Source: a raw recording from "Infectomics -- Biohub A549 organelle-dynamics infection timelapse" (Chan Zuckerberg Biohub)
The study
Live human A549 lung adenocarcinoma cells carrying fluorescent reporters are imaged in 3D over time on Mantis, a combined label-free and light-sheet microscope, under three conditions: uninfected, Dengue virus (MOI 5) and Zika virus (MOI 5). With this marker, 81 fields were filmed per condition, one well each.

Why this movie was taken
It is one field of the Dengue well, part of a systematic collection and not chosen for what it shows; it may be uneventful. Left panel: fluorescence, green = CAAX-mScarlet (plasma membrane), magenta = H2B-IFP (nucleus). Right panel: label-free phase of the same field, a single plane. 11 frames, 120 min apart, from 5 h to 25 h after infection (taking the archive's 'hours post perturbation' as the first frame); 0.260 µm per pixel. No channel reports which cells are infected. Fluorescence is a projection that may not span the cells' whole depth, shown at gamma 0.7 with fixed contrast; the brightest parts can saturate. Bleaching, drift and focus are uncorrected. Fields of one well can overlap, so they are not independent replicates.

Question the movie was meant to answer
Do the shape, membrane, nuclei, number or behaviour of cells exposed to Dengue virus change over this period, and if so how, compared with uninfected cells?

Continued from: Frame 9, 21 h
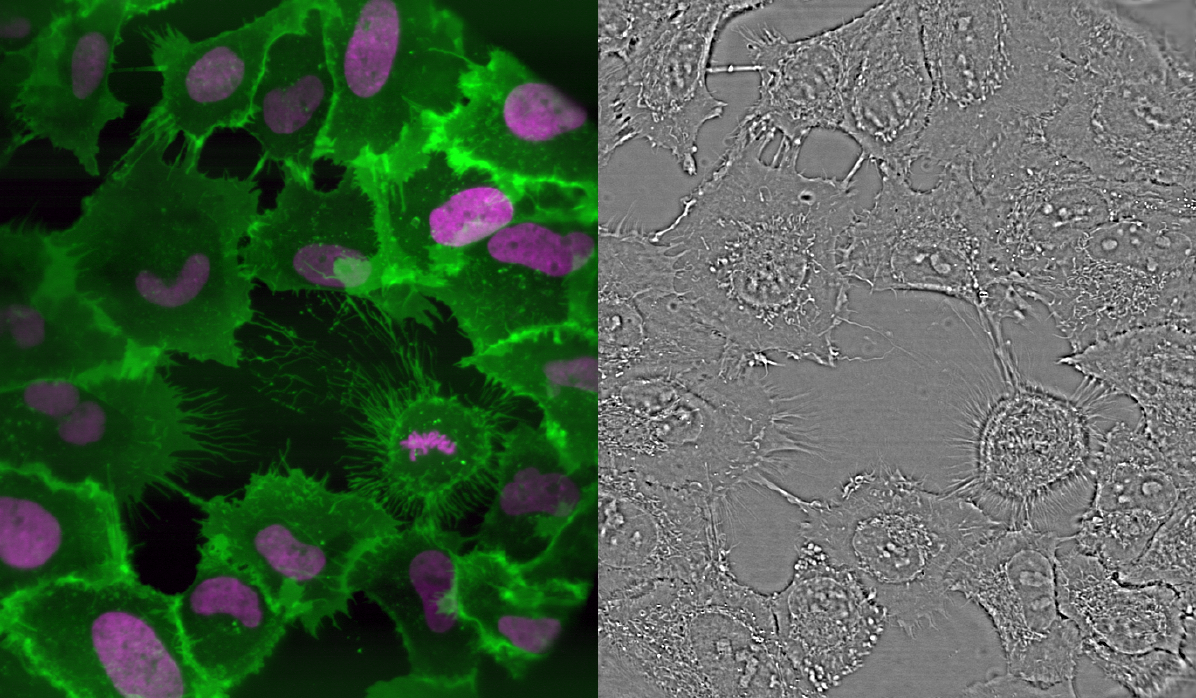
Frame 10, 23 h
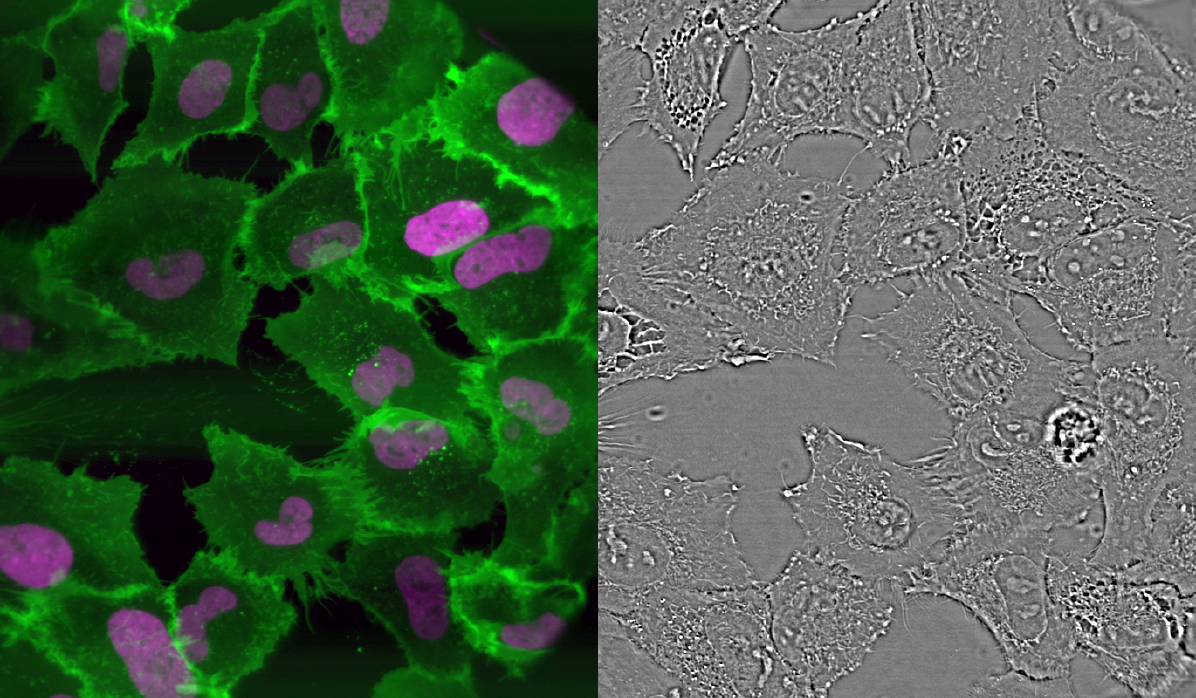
The mitotic cell has almost certainly completed division. Two spread daughters, each with a decondensed H2B-labelled nucleus, occupy its site, so segregation, cytokinesis and re-adhesion took under two hours. CAAX puncta now sit on opposite, outward-facing sides of both nuclei, as expected if endolysosomes were shared out and regrouped near the centrosomes. Both nuclei are notched, perhaps from recent reassembly; infection need not be involved.

The upper-left sisters' bridge is no longer visible, probably after abscission. The two presumed daughters of the notched-nucleus cell have spread and lost most of their blebs, keeping bent, constricted nuclei. The left-hand puncta-bearing cell has withdrawn from view, leaving fibres at the field edge, so its fate is unknown.

Vacuoles are the main new feature. Phase shows a honeycomb of large vacuoles around the nucleus of a cell at the left edge, and smaller ones in an upper-left sister, the upper-right bright-nucleus cell and the lower-right cell. Stress, macropinocytosis, swollen endolysosomes, dilated ER or a late viral effect could explain them; the sharp walls of the honeycomb argue against focus alone. A refractile granular body without clear H2B, beside the daughters, may be debris from a dead cell; I saw no death itself.

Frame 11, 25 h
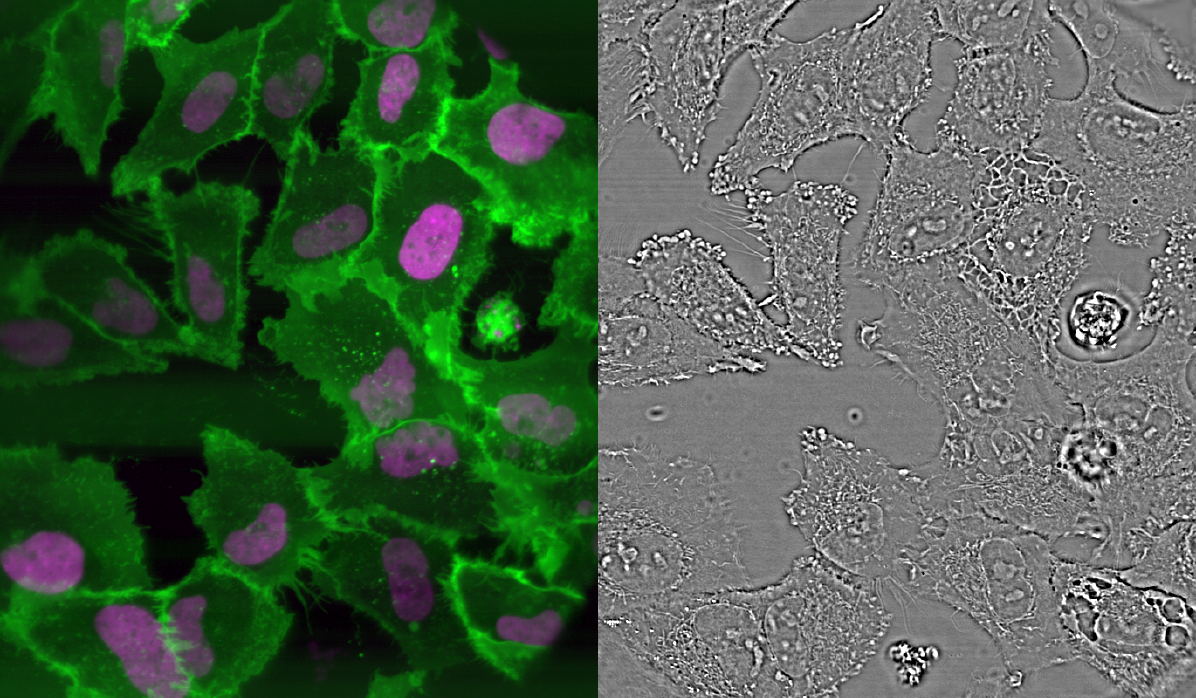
One upper-right cell has probably died by apoptosis, the first convincing death here. Within the area it occupied at 23 h, about 18 µm from where its elongated nucleus lay, a shrunken, CAAX-rich, refractile body with many small bright H2B fragments now sits in a cleared space, and the nucleus is gone. Scattered chromatin argues against mitotic rounding, though the collapse itself was not seen and a drifting corpse remains possible. The refractile body beside the mitotic cell's daughters persists, and a refractile cluster with faint H2B has appeared in the lower gap, probably a corpse or its fragments from elsewhere.

The bright-nucleus neighbour now holds a honeycomb of enlarged vacuoles, as does the lower-right cell. Swollen endolysosomes, dilated ER or macropinosomes are plausible. In the left-edge cell and the upper-left sister the vacuoles have largely gone, so vacuolation can apparently reverse within two hours. A late Dengue effect is possible, but nothing identifies infected cells.

Proliferation continues: two smaller, bleb-edged cells with similarly dim nuclei replace the large middle-left cell, most likely after division. A second nucleus at the top could reflect division or immigration. The mitotic cell's daughters have become more scalloped, suggesting abnormal nuclear reassembly or deformation. Death, vacuolation and division coexist; only uninfected fields can show whether this is excessive.

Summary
These A549 cells moved by extending ruffled, CAAX-rich fronts and pulling free of rear adhesions, which left retraction fibres. From 5 to 19 h they mostly crawled, repolarised and overlapped their neighbours, while nuclei bent and often recovered, as expected of mechanical deformation. Division continued throughout. A two-tailed cell probably divided by 11 h, a lower-right cell by 13 h and the upper-left cell by 19 h, the last two leaving thin bridges that were gone by 15 h and 23 h. The notched-nucleus cell most likely divided by 21 h. A puncta-bearing cell was caught in mitosis at 21 h, anchored by retraction fibres, and by 23 h two spread daughters occupied its site. The middle-left cell probably divided by 25 h. Visible nuclei rose from roughly 14 to 22, but cells also crossed the field edges, so this is not a growth rate. Vacuoles became conspicuous at 23 h, with honeycombs in one cell then and in two others at 25 h, when one cell also appeared to have died by apoptosis, with scattered H2B fragments.

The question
The movie answers partly. Most cells kept intact membranes, crawled and divided through 25 h, so this field shows no widespread rounding, fusion, detachment or cell-cycle arrest. The candidate late effects are honeycomb vacuoles (23–25 h) and dying cells (25 h). Three uninfected fields, inspected from 17 to 25 h, showed neither honeycombs nor shrunken corpses with scattered chromatin. A second Dengue field showed blebbed or shrunken refractile cells from 21 h and a honeycomb cell at 25 h, and a Zika field showed dying cells by 25 h. At 25 h, highly contrasted phase texture, to which both features contribute, covered about 5–9% of the two Dengue fields and 8% of the Zika field, against 0.6–2% of the uninfected ones. Late death and vacuolation are therefore probably linked to infection, but with one well per condition a well effect cannot be excluded. Nuclear lobing is not a convincing effect: distinctly lobed nuclei made up 37–47% here at 23–25 h, 9–36% in uninfected fields and only 12–22% in the second Dengue field. Divisions and crawling also occurred in uninfected fields. Attribution to individual cells needs infection staining and counts across independent wells.

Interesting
1. Honeycomb vacuoles lack obvious CAAX-rich rims, and one cell at the left edge had them at 23 h but not at 25 h. They could be swollen endolysosomes, dilated ER or macropinosomes. Zika, a relative, causes paraptosis-like vacuolation with ER dilation in human myoblasts (PMC7508361), but loss of the vacuoles here suggests they need not be terminal. Their presence is fairly certain, their identity unknown. Dextran uptake, LAMP1 and ER markers, with viral NS3 or dsRNA staining, would identify the compartment and test association with infection.

2. The daughters of the 21 h mitosis have notched nuclei at 23 h and scalloped ones at 25 h, and both presumed daughters of the notched-nucleus cell have bent nuclei. Multilobed nuclei also occur in uninfected A549 fields from 5 h onward, so reassembly errors or deformation in this tumour line are simpler than a viral cause. I am fairly sure of the shape, not the cause. Filming every few minutes with a lamin marker, and comparing daughters in uninfected wells, would separate these.

3. CAAX puncta marked two cells from 5 h. In one they remained during mitosis and were present in both daughters; in the other they became indistinct by 21 h, before it left view. They are probably endolysosomes partitioned at division, a cell state already present at 5 h rather than a late viral sign. I am fairly sure of persistence in the first cell, less of identity. LysoTracker or LAMP1 labelling with pre-infection imaging would test it.

